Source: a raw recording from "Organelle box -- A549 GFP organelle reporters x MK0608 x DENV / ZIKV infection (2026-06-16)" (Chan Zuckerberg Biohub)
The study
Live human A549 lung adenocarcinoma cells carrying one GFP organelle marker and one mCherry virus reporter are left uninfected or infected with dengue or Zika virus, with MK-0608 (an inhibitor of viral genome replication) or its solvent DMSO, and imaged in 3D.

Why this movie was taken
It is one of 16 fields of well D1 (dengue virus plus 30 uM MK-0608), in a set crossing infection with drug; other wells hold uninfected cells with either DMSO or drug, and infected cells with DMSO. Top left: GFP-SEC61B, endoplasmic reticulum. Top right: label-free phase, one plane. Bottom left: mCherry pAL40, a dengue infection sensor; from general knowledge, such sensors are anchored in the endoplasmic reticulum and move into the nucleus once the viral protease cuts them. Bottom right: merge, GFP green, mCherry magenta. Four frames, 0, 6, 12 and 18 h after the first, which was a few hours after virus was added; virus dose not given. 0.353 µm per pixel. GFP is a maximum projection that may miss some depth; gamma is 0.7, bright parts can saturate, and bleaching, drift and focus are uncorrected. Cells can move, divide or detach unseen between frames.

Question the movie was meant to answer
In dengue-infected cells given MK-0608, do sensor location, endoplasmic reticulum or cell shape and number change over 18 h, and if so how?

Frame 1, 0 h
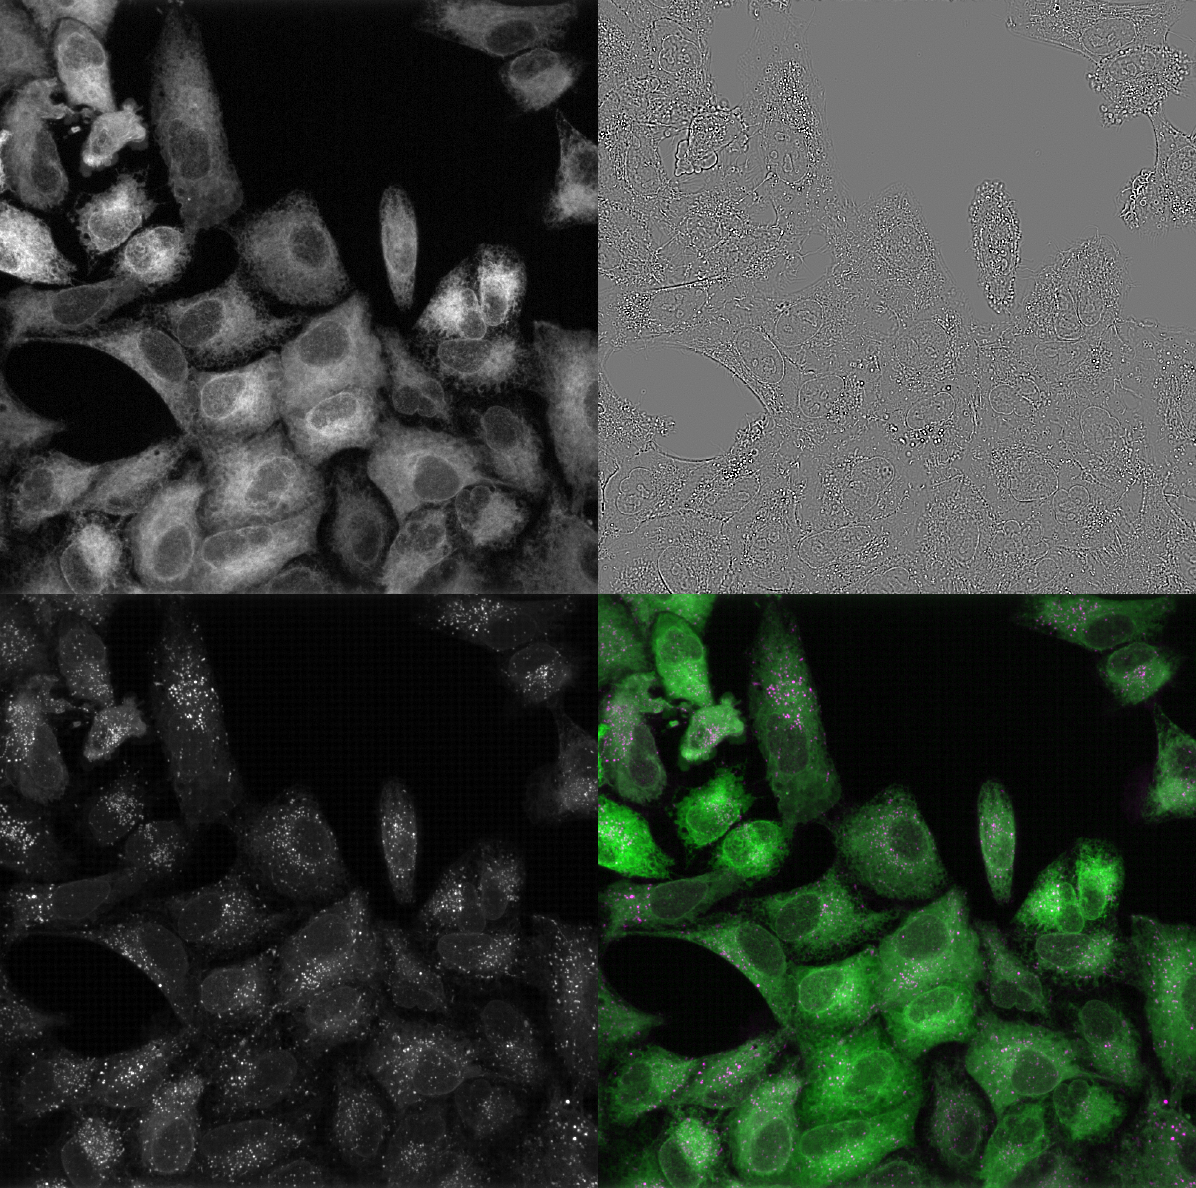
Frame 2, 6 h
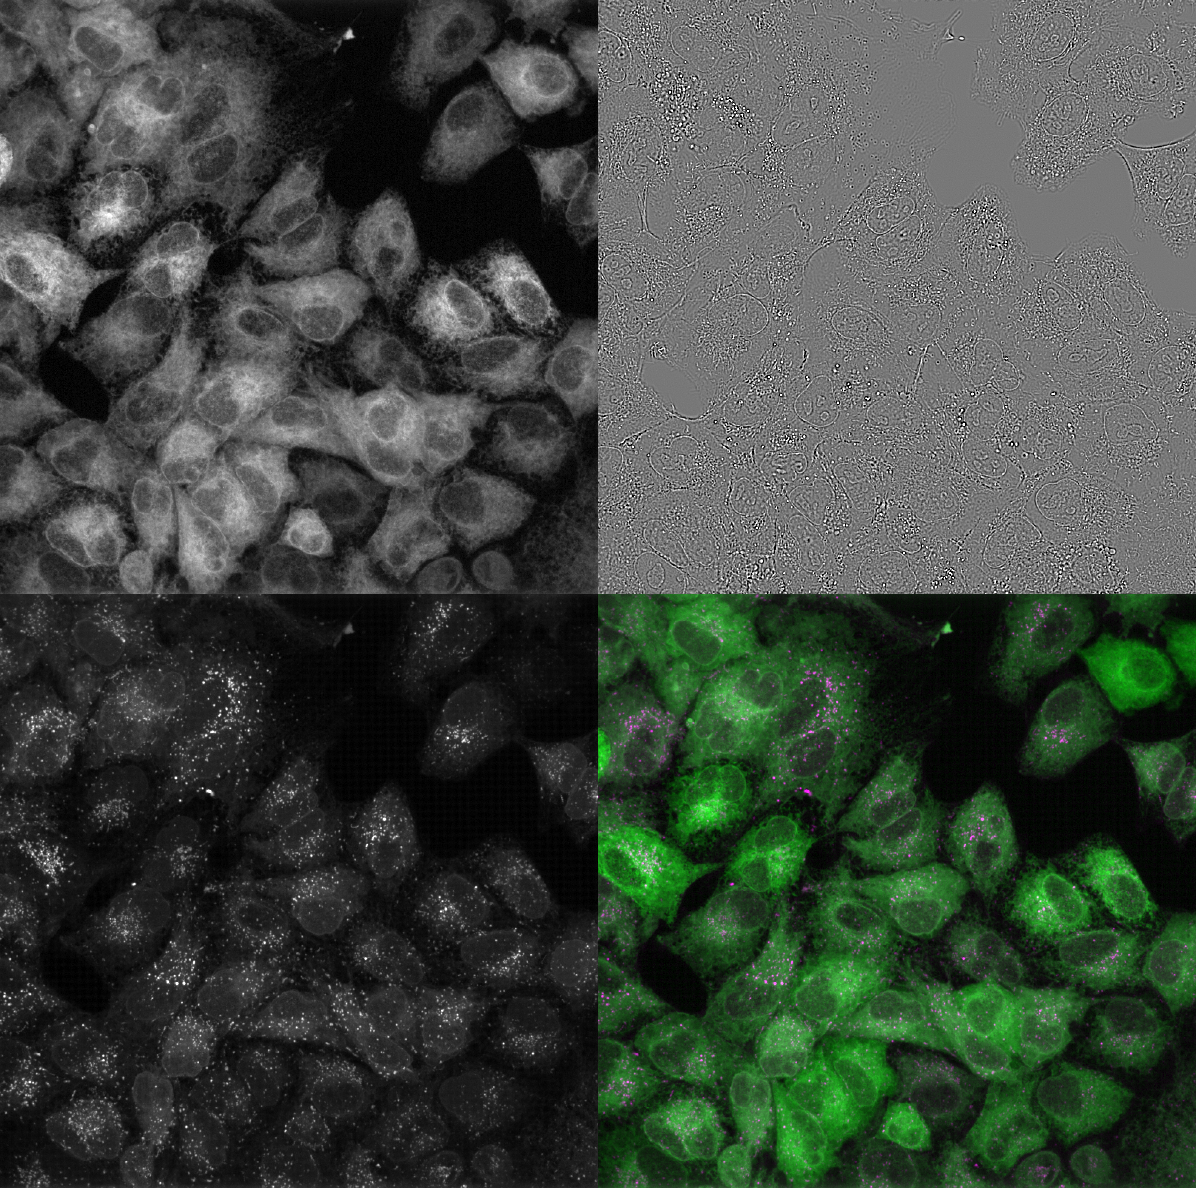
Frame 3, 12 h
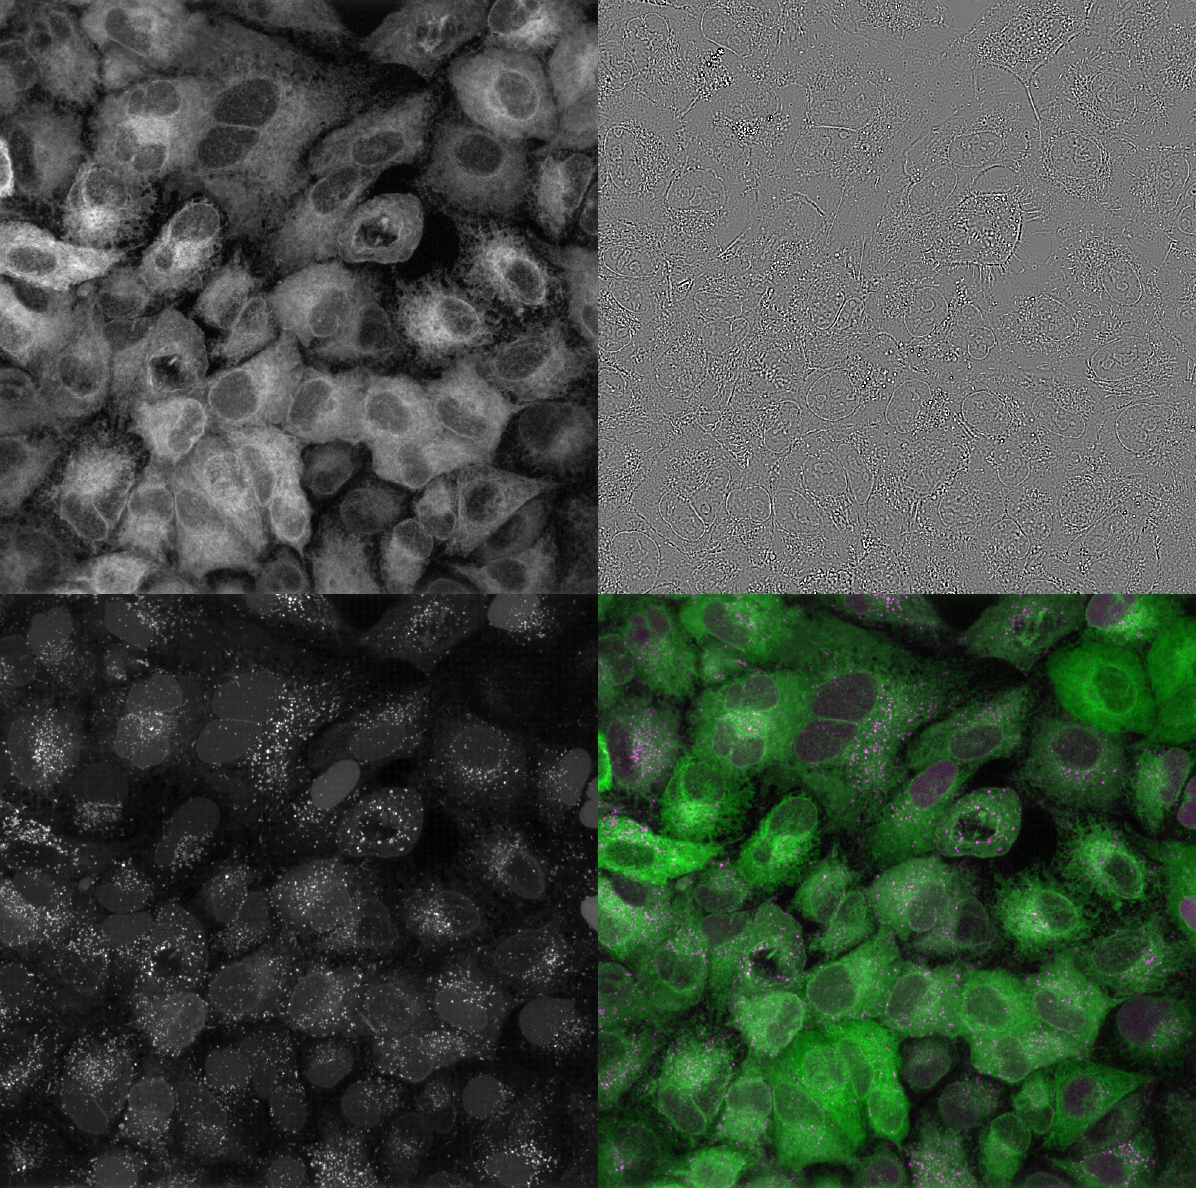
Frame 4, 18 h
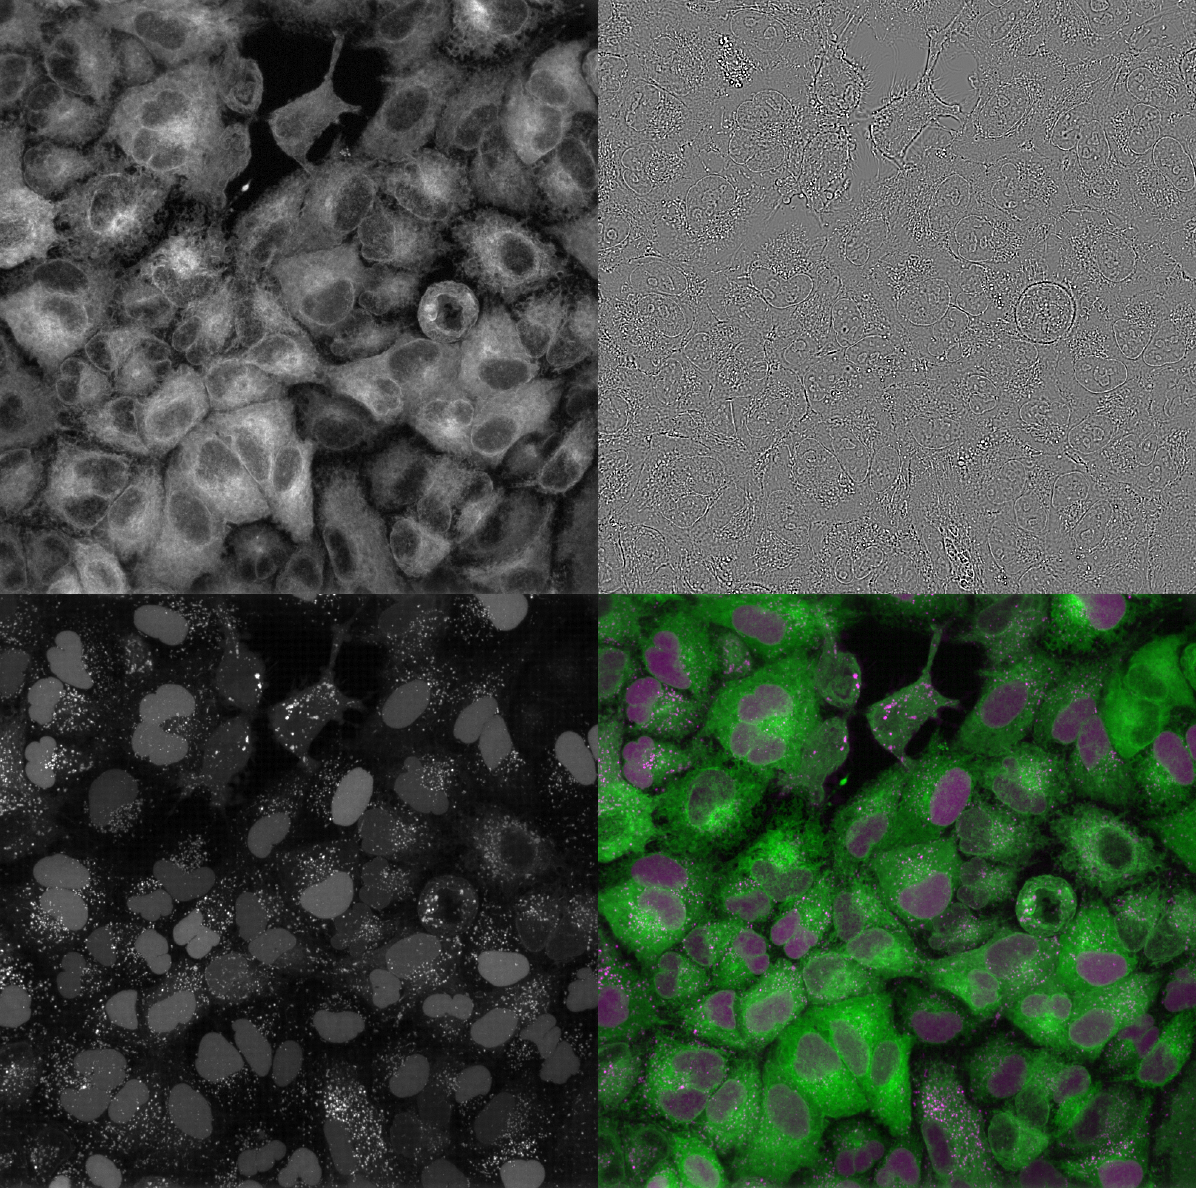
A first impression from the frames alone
Sensor cleavage without the dense juxtanuclear ER mass: two infection readouts separate. Seen: at 18 h many nuclei are filled while SEC61B stays continuous from envelope to lacy edge, with no dense mass beside the nucleus. Known from the set: most cells of the infected DMSO field gather SEC61B into such a mass. Inference: ER remodelling may need more viral protein or new RNA than sensor cleavage does. MK-0608 may then hold cells in a protease-positive state before replication compartments form. Simple delay is the main alternative.

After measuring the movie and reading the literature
Drug-treated infected cells: sensor fires, ER stays spread
In two fields of dengue-infected cells given a drug that blocks copying of the viral genome, 47 of 52 cells with sensor-filled nuclei at 18 hours lacked the dense clump of endoplasmic reticulum common in untreated infected cells, but untreated cells also fill their nuclei before clumping, so slowed infection may explain it.

What cannot be tested comes first: filming ends at 18 h and no viral protein or RNA is stained, so a lasting hold cannot be told from a delay, and the mechanism is inferred.

Dengue gathers the endoplasmic reticulum into a dense mass beside the nucleus, and its protease frees an ER-anchored sensor that then fills the nucleus. The first reader saw filled nuclei without the mass under MK-0608 and proposed that the drug separates these signs.

The observation holds. In two drug fields at 18 h, 47 of 52 filled nuclei lack a compact SEC61B mass; in two infected DMSO fields at 12-18 h, 83 of 106 cell-frames have one and 23 do not. A count needing no nuclear segmentation gives 2 and 3 dense blobs per drug field at 18 h, 58 and 42 per DMSO field, 4 and 6 in uninfected fields. Uninfected fields show no filled nuclei by eye. The maximum projection may miss depth, but all wells share it, and saturation would hide rather than create the gap.

The reader's own test was to match nuclear mCherry. Against DMSO cells at 12 h the gap survives: 14 of 17 DMSO cells but 0 of 13 drug cells are compact at similar nuclear signal and ratio, although DMSO ratios remain higher. Against DMSO cells at 6 h it largely disappears: 5 of 15 DMSO and 3 of 14 drug cells are compact (hand-seeded). Restricting that to similar ratios leaves 3 of 6 against 1 of 8, too few to decide. So nuclei usually fill before the ER gathers even without drug. Sensor conversion is also less complete under drug. Of four drug cells followed from 12 to 18 h, two stayed spread and two became more compact, which favours delay.

My reading is that a sensitive, cumulative sensor fires on little protease, while ER clustering needs more viral membrane protein, which the drug makes scarce or late. Published work supports the protein part: nonstructural proteins alone cluster ER or build organelle-like structures without RNA copying. That argues against new RNA being strictly required.

No paper comes with the record and none was found. The nearest opened paper shows nuclear reporter rising with perinuclear ER signal in dengue infection; JNJ-A07 and VCP inhibitors already separate viral protein production from organelle formation. What is left as new is the matched live comparison under a nucleoside inhibitor, in one well per condition. Filming to 48 h with NS3, NS4B and dsRNA stains would decide.

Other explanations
Percentages overlap, because delay and threshold are two forms of the favoured account.
1) Pure delay, same path 6-12 h late: about 45%. For: DMSO cells fill before clumping; 2 of 4 followed drug cells compact. Against: 0/13 v 14/17 at roughly matched signal and ratio, though a cumulative signal hides time and rate and ratios were not equal.
2) Lasting hold because new RNA is needed for ER clustering: about 10%. No frame after 18 h; expression studies argue against an RNA-synthesis requirement.
3) MK-0608 acting on ER shape or clustering directly: about 5%. Uninfected drug ER looks like uninfected DMSO ER in one field each; a block on clustering itself is untested.
4) Artefact: under 5%. The archive's maximum projection may miss depth and could hide a mass above or below, or make thick cells look compact; but all wells share projection and contrast, and 83/106 DMSO cell-frames show the mass. Display gamma was inverted; saturation acts against the finding. Reduced size and four frames cannot create the difference, but 6 h gaps limit following cells.
5) Nuclear mCherry unrelated to infection: under 3%. No filled nuclei by eye in 2 of 2 uninfected fields; one automatic false positive in A1_7 at 12 h.

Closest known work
Nearest: PMC9640912 (opened, passages): ER-anchored DENV protease reporter with an ER marker, live. Same: nuclear signal from about 8 h, correlated with perinuclear ER intensity. Differs: U2OS/Huh7; no polymerase inhibitor and no separation of the readouts in the passages read. 
PMC10754076 (opened, passages and sections 2.3-2.5): flavivirus concentrates ER in perinuclear compartments; ZIKV NS1-4B suffices; bortezomib or a FASN inhibitor reduces them. Differs: HeLa, mainly ZIKV, no protease sensor or nucleoside inhibitor in the parts read. 
PMC6714791 (opened, passages): TBEV NS proteins form compartments without RNA replication. 
PMC8540793 (opened, passages): DENV vesicle packets without replication; VCP inhibitors reduce them with NS3 unchanged. 
PMC11271582 (opened, passages): JNJ-A07 blocks DENV organelle formation with no significant effect on processing kinetics. 
PMC12336820 (opened, passages): protease reporter for cleavage determinants; no ER-shape comparison under a polymerase inhibitor in the passages. 
PMC4862633 (not opened, abstract): MK-0608 (7DMA) inhibits ZIKV. 
Left as new: only the live, per-cell comparison of sensor and ER mass under a nucleoside inhibitor, matched for sensor signal.

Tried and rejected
First segmentation traced whole cells before nuclei filled; replaced with filters on core texture, SEC61B hole and ratio. Whole-field percentages above 3x median were confounded by bright and dim cells, so local blobs were used. One intensity bin is not enough since cleavage is cumulative, so ratio was also matched. The first 6 h comparison included dim or misplaced seeds; repeated without them, and by ratio. An earlier statement that drug cells filled at 12 h "mostly" still lack the mass at 18 h was dropped: only 4 were followed and 2 rose. Following more cells failed on 6 h gaps and movement.

